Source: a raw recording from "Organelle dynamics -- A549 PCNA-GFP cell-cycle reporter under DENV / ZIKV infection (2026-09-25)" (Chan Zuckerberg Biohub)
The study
Raw live imaging of A549 human lung adenocarcinoma cells endogenously tagged with PCNA-GFP, a reporter of DNA replication foci and so of S phase. Cells were left uninfected (well C2) or infected with Dengue (C3) or Zika virus (C4), both at MOI 5, with 33 fields filmed per condition; 70,000 cells were seeded per well.

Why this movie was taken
It is one Zika field from this systematic collection, made to follow the same cell-cycle marker with and without infection; it was not chosen for what it shows. Left panel: PCNA-GFP in white, an archive projection that may not span the cells' full depth, reduced in size, gamma 0.55, fixed contrast; the brightest parts can saturate. Right panel: label-free phase of the same field, one plane. 0.227 µm per pixel; 91 frames, 30 min apart, from 3 to 48 h after infection, so virus was added before the first frame. No channel reports which cells are infected. Bleaching, drift and focus are uncorrected. Fields of one well can overlap and are not independent replicates.

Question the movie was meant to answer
How, if at all, do PCNA-GFP level and pattern, cell division and cell shape change over time in a Zika-exposed culture, and how does this compare with the uninfected and Dengue wells?

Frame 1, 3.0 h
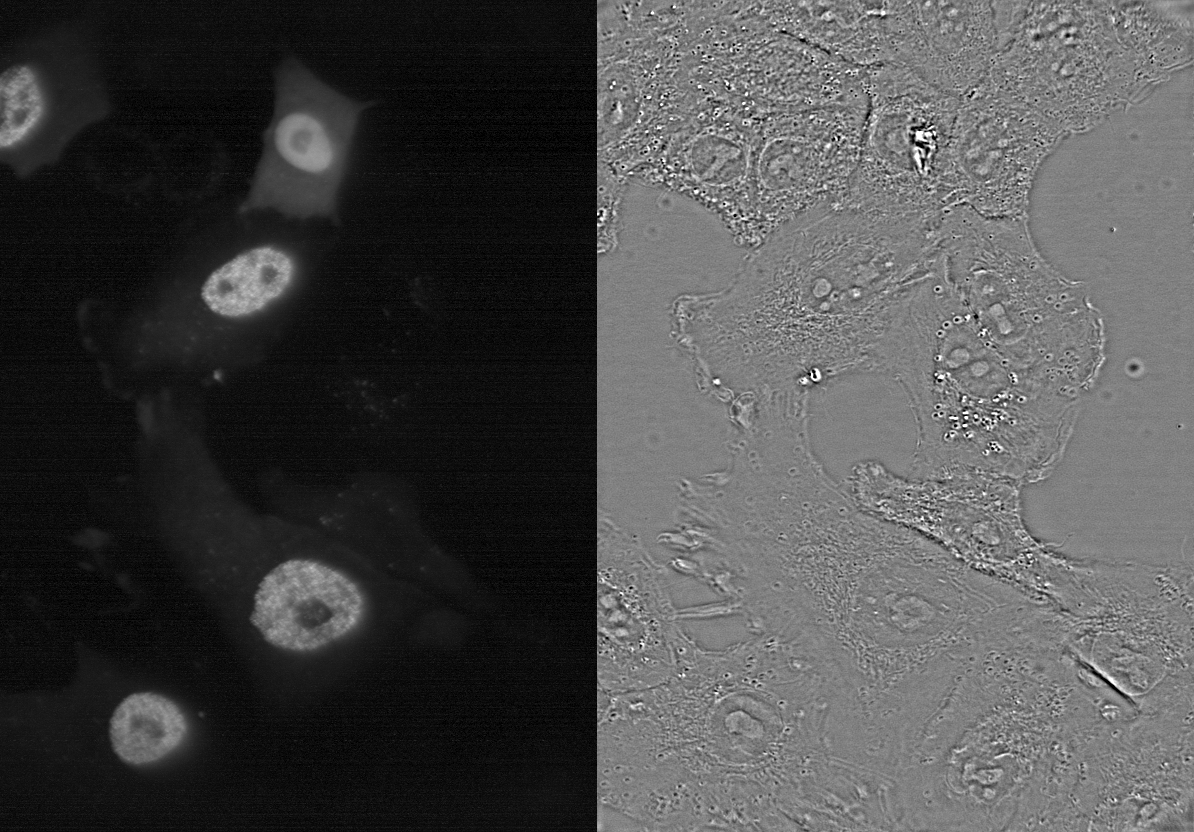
PCNA is the ring-shaped clamp that holds DNA polymerases on the template, so the tagged protein reports where DNA is being copied. Outside S phase it is spread smoothly through the nucleus. Early in S it gathers into many fine foci that spare the nucleoli, and late in S into fewer, larger ones. Zika is an RNA virus that replicates on ER membranes in the cytoplasm, so any effect on this nuclear marker would be indirect, through cell-cycle control, stress or death. At 3 h, other work would place the virus around entry and first translation, and nothing here shows which cells are infected.

The culture looks healthy and unsynchronised. A549 cells lie flat in a patchy sheet, with ruffled lamellipodia at open edges, prominent nucleoli and no obvious mitotic rounding. Several nuclei carry finely granular PCNA with dark nucleolar gaps, most clearly the large and the elongated one, consistent with early to mid S phase. A smaller cell near the top has smooth nuclear PCNA plus clear cytoplasmic signal, so it is probably outside S. Many cells seen in phase have almost no PCNA-GFP; they may be untagged, weakly expressing or resting. One spread cell has two nucleus-like profiles beside a cluster of vesicles or droplets, perhaps binucleate, and too early to blame on virus.

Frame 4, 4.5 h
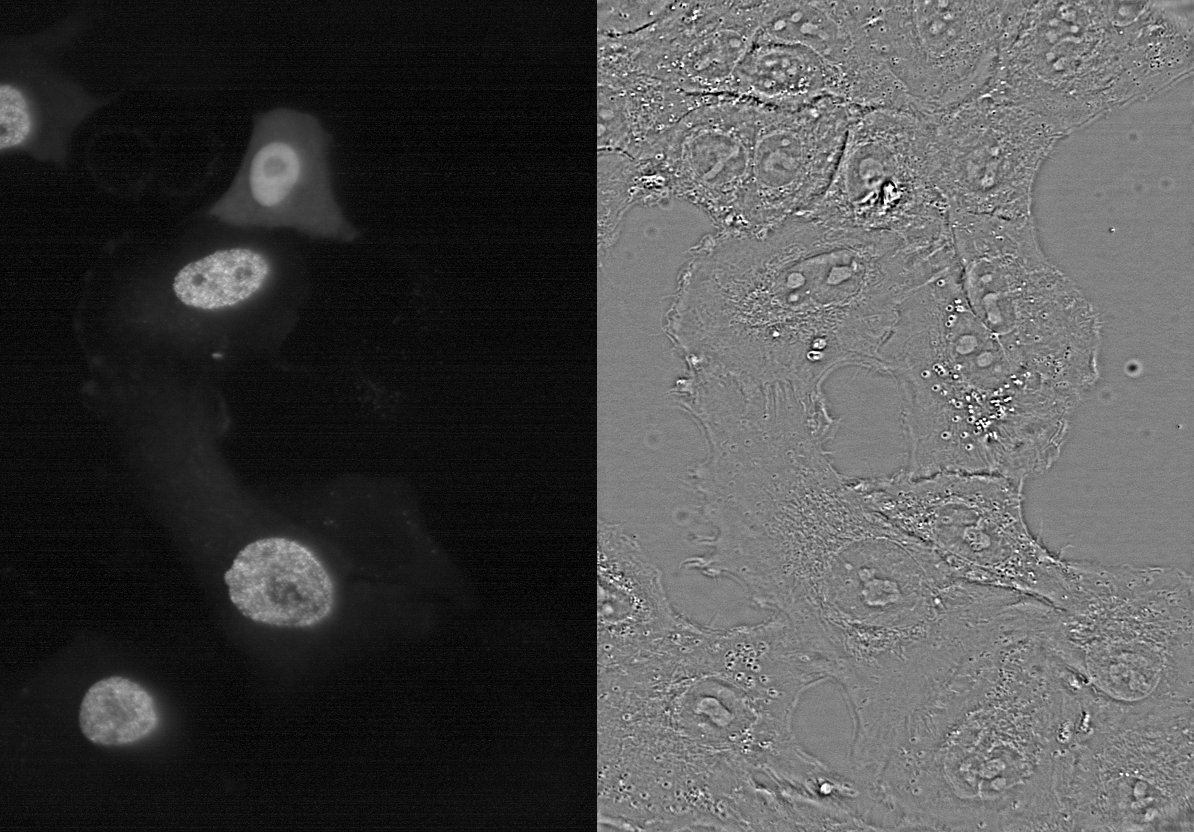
At least one cell in this culture is probably dividing. In the crowded patch at the top, two sharply rounded, touching cells stand out at 3.5 h, where no clear nucleus could be made out at 3.0 h. By 4.0–4.5 h they have flattened and distinct nuclei with nucleoli are visible, as expected for daughters respreading after cytokinesis. They have little PCNA-GFP, so the marker cannot confirm this.

The S-phase cells keep replicating, with no abrupt PCNA loss. In the largest nucleus, small foci now dot the formerly dark nucleolar gap and the rim is finely beaded. This may mean mid-S replication reaching perinucleolar and peripheral chromatin, although nuclear rotation or focus could look similar. The cell with cytoplasmic PCNA stays smooth while it moves and reshapes, still consistent with being outside S.

The sheet is also remodelling: the narrow cell broadens and a new gap opens near the bottom, ordinary motility that does not point to infection.

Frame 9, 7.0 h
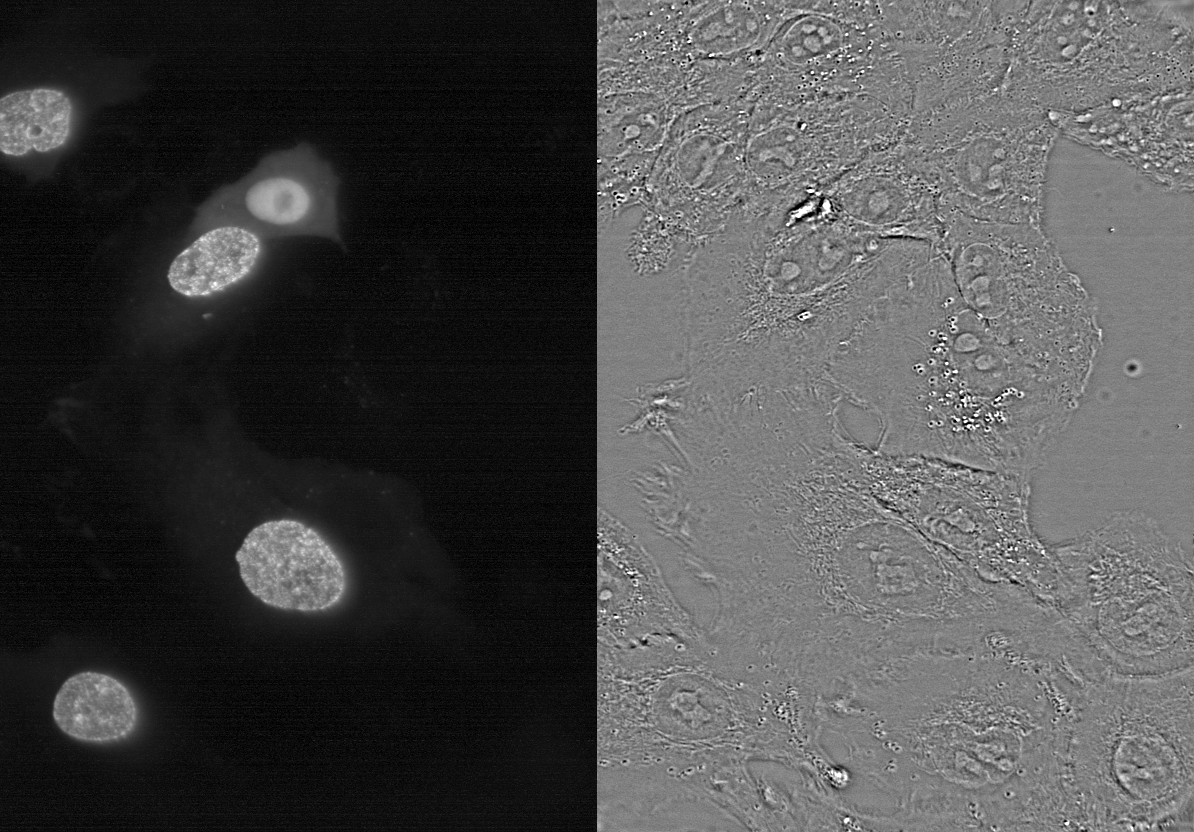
The tagged S-phase cells keep copying their DNA, and their replication programme seems to be advancing. In the elongated nucleus, two nucleolar gaps are clear until about 5.5 h. By 7.0 h they have largely filled in, while brighter PCNA foci stand out in the interior and along the rim. The largest nucleus has also lost most of its remaining gap and keeps a beaded edge. The same shift in two separate cells strengthens the earlier mid-S reading, in which PCNA is loaded on later-replicating chromatin around nucleoli and at the nuclear periphery, although focus could still contribute. The lower nucleus stays granular, with a few brighter spots that vary between frames, so its stage is uncertain.

The cell with cytoplasmic PCNA stays smooth, so it has shown no S-phase entry in 4 h.

The spreading cells close the lower gap and nearly seal the central one, with transient ruffling at the left edge. I see no clear new division, death or cytopathic change, so any Zika replication is not yet visibly disturbing replication or motility.

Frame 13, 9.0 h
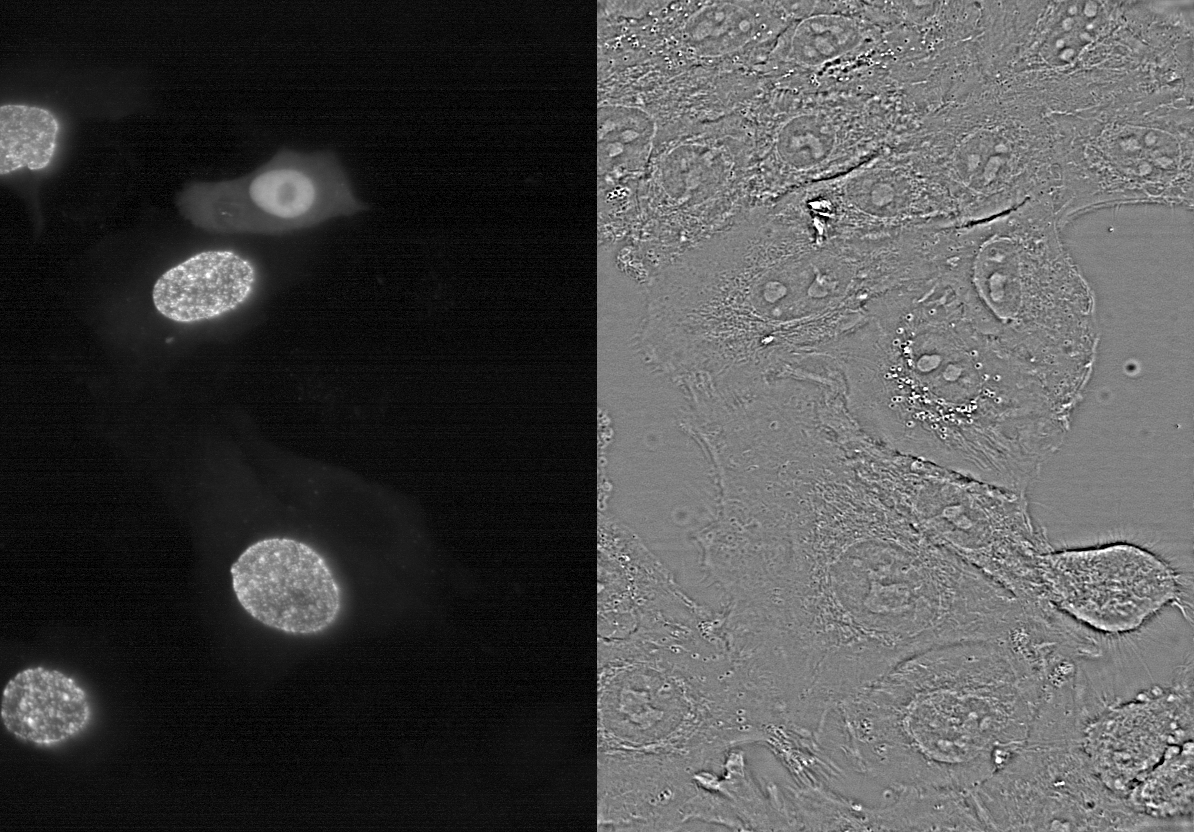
Two neighbouring cells in the lower right appear to enter mitosis, so exposure to virus has not stopped division across this culture. The lower cell is flat at 8.0 h, has rounded on retraction fibres by 8.5 h, and at 9.0 h becomes two granular bodies separated by a cleft, probably daughters after cytokinesis. The cell above it rounds between 8.5 and 9.0 h. Its retraction fibres favour mitosis over death, but division is not yet visible. Both have negligible PCNA-GFP, and their infection status is unknown.

Replication also advances in tagged cells. In the lower nucleus, fine PCNA grain gives way over successive frames to discrete bright foci, placing it more firmly in S, probably mid to later S. Foci strengthen in the elongated nucleus, while the largest changes little. The cell with cytoplasmic PCNA remains smooth.

The supposed binucleate cell now looks more like two cells: its nuclei have moved apart and droplets surround only one, although no border is clear.

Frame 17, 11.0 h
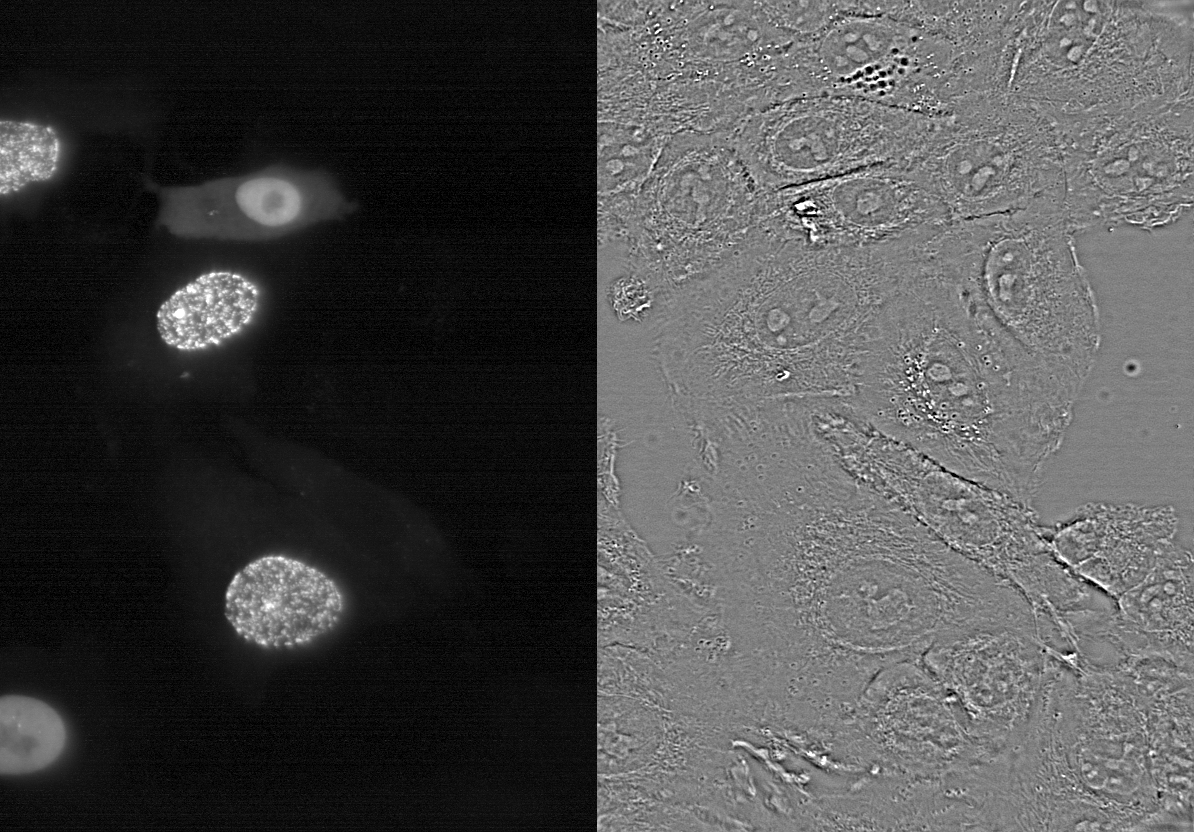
The lower-left tagged cell finishes S phase. Its coarse PCNA foci are still strong at 9.5 h, only a few remain at 10.0 h, and by 10.5–11.0 h PCNA is smooth but still nuclear. This is the expected unloading of clamps as the last DNA is copied, so the cell is probably now in G2. It confirms the late-S reading at 9.0 h and shows replication being completed, not just continued, in this exposed culture.

The other S-phase cells follow behind. The elongated nucleus resolves into fewer, brighter clumps, typical of late-replicating heterochromatin, and the largest sharpens its foci around one bright cluster. The cell with cytoplasmic PCNA stays smooth.

Division is also brisk. The rounded cell at the right cleaves with blebbing by 9.5 h and its daughters respread. A third cell, below the largest nucleus, rounds by 10.0 h and is two cells by 10.5 h. One cell at the top enlarges its vesicles, which may be droplets or vacuoles and cannot be assigned to virus.

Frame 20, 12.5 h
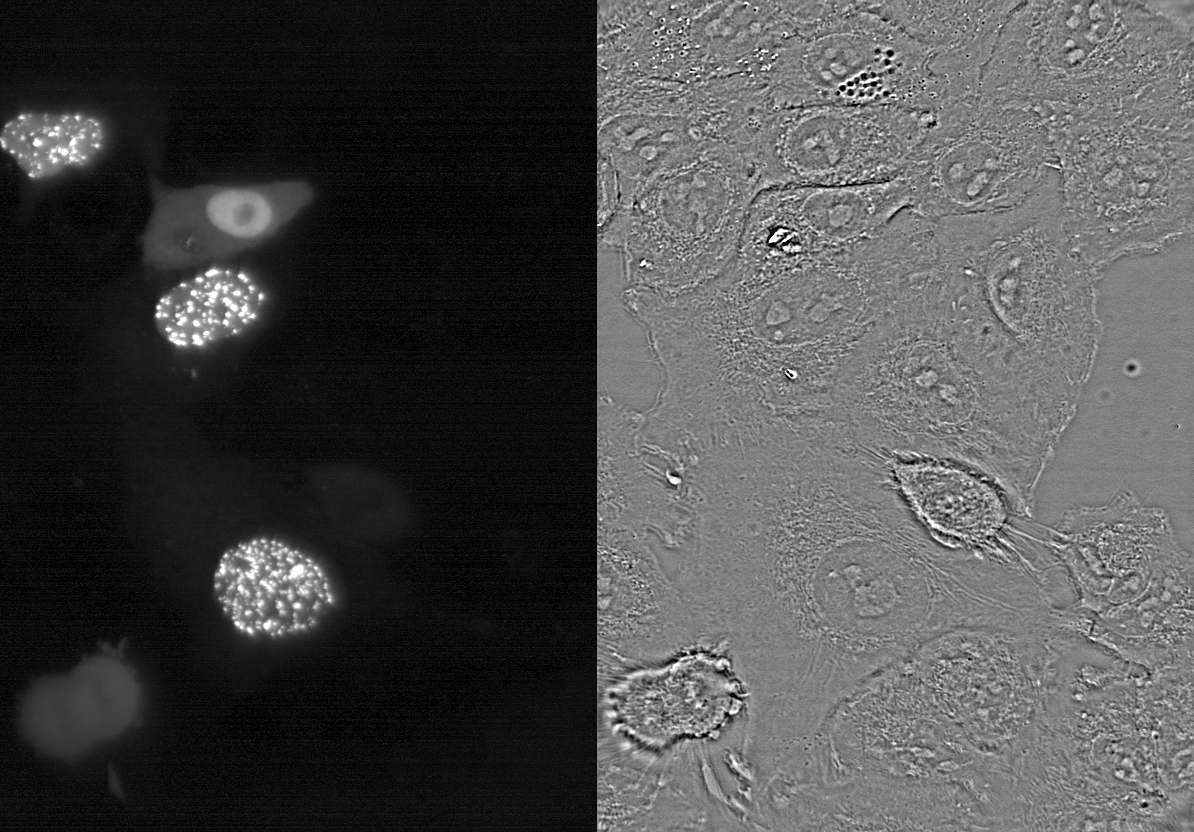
The tagged lower-left cell leaves G2 and enters mitosis, confirming that it had finished replication. Its PCNA is still confined to the nucleus at 11.5 h. By 12.0 h it has spread through a still-flat cell, leaving only a faint nuclear outline, and by 12.5 h the cell has rounded on retraction fibres with PCNA throughout. This order fits nuclear envelope breakdown releasing unbound PCNA, so the lower signal probably reflects dilution rather than degradation. G2 lasted only about 1–2 h, so no prolonged G2 arrest held this cell. Division is not yet visible.

The narrow central cell shortens, then rounds on retraction fibres by 12.5 h, probably also entering mitosis.

Three other tagged nuclei move deeper into late S: fine PCNA foci merge or give way to fewer, larger ones, most clearly in the upper-left and elongated nuclei, while the largest lags. The cell with cytoplasmic PCNA remains smooth after 9.5 h, so it may be in a long G1 or resting.

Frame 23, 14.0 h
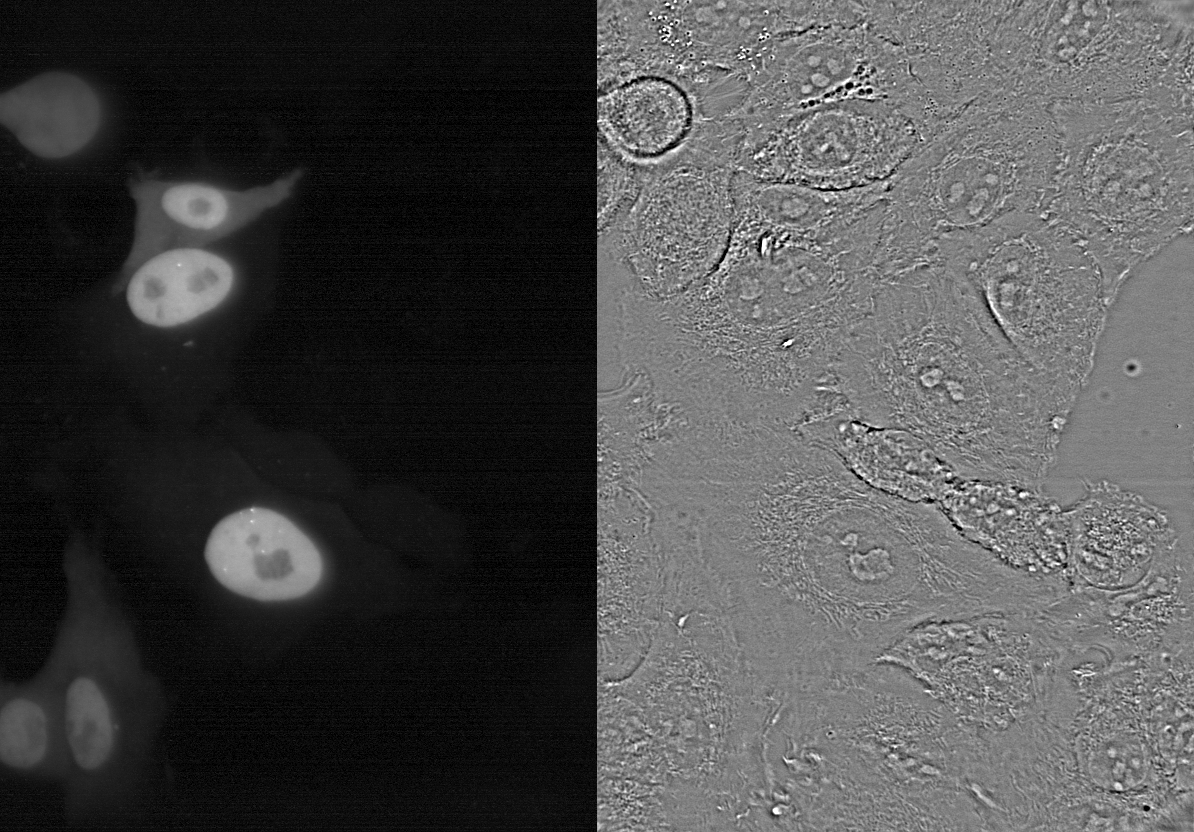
Three tagged cells finish copying their DNA within about an hour of one another. The upper-left and elongated nuclei lose nearly all their PCNA foci between 12.5 and 13.0 h. The largest thins to fewer, coarser foci, then follows by 13.5 h. The released clamps spread through the nucleoplasm and again outline the nucleoli, while a few residual spots may mark the last replication or repair sites. Such a fast loss could also mean replication collapse, but the upper-left cell then rounds up with PCNA throughout by 14.0 h, probably entering mitosis after a G2 of about 1 h. The other two remain nuclear, presumably in G2.

The lower-left cell divides by 13.0 h. Its flattening daughters regain nuclear PCNA over the next hour, as expected when rebuilt envelopes resume import, yet keep cytoplasmic signal. That resembles the persistently smooth cell and supports its G1 reading. The central cell has also divided by 13.0 h, so exposure has not visibly blocked the cycle here.

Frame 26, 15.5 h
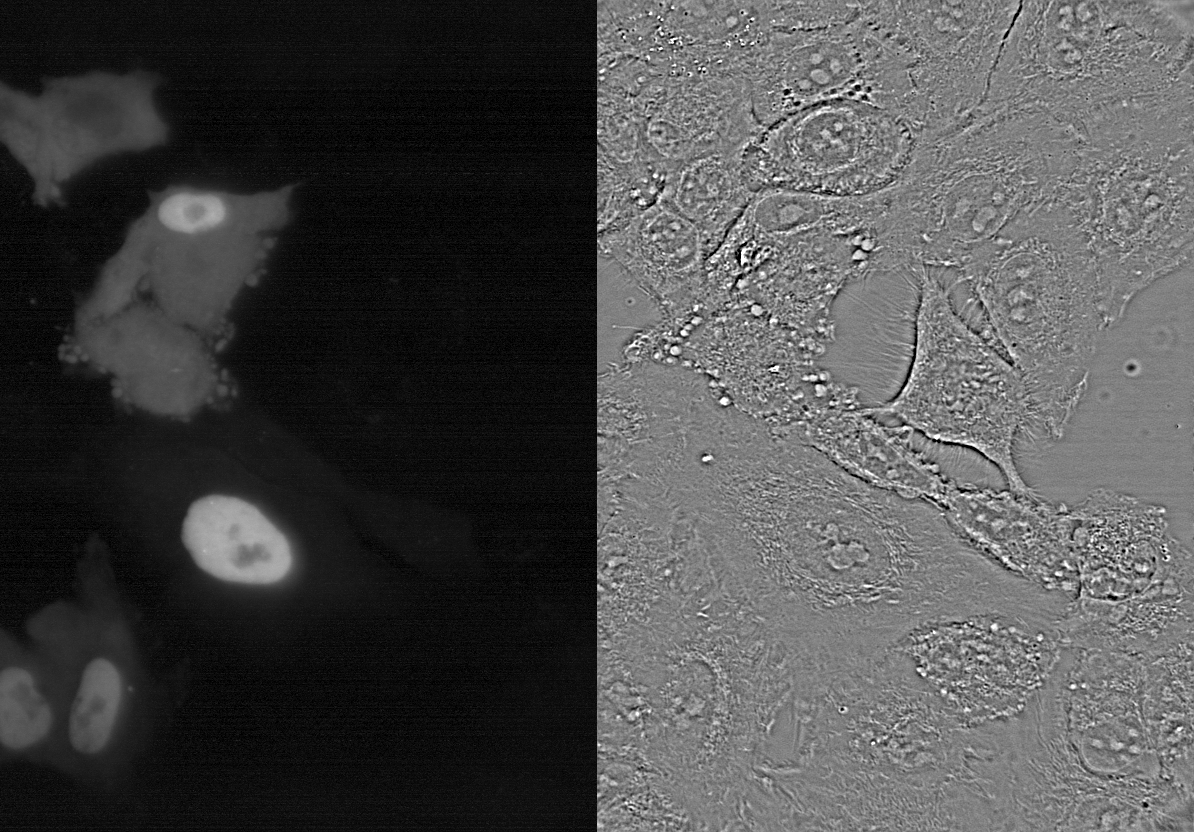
The elongated tagged cell goes from G2 through division in about an hour, so the rapid loss of its foci at 13.0 h was completed replication, not collapse. Its nucleolar gaps fade at 14.5 h, as expected when nucleoli disassemble in prophase. By 15.0 h it has rounded, with PCNA throughout except for a dark bar, most likely the metaphase plate: condensed chromosomes exclude the unloaded clamps. By 15.5 h it is two blebbing daughters without visible nuclear PCNA, so import has probably not yet resumed.

The upper-left cell has divided by 14.5 h and respreads, its PCNA still diffuse. Its untagged neighbour also splits by 14.5 h, and both daughters soon show nuclei. An untagged central cell loses visible nucleoli, then retracts on fibres, probably entering mitosis; this shrinkage opens the new gaps.

The largest nucleus remains intact about 2 h after S, with fewer residual spots, still consistent with G2. The persistently smooth cell extends toward the retracting divider. I see no mitotic arrest or clear cytopathic change.

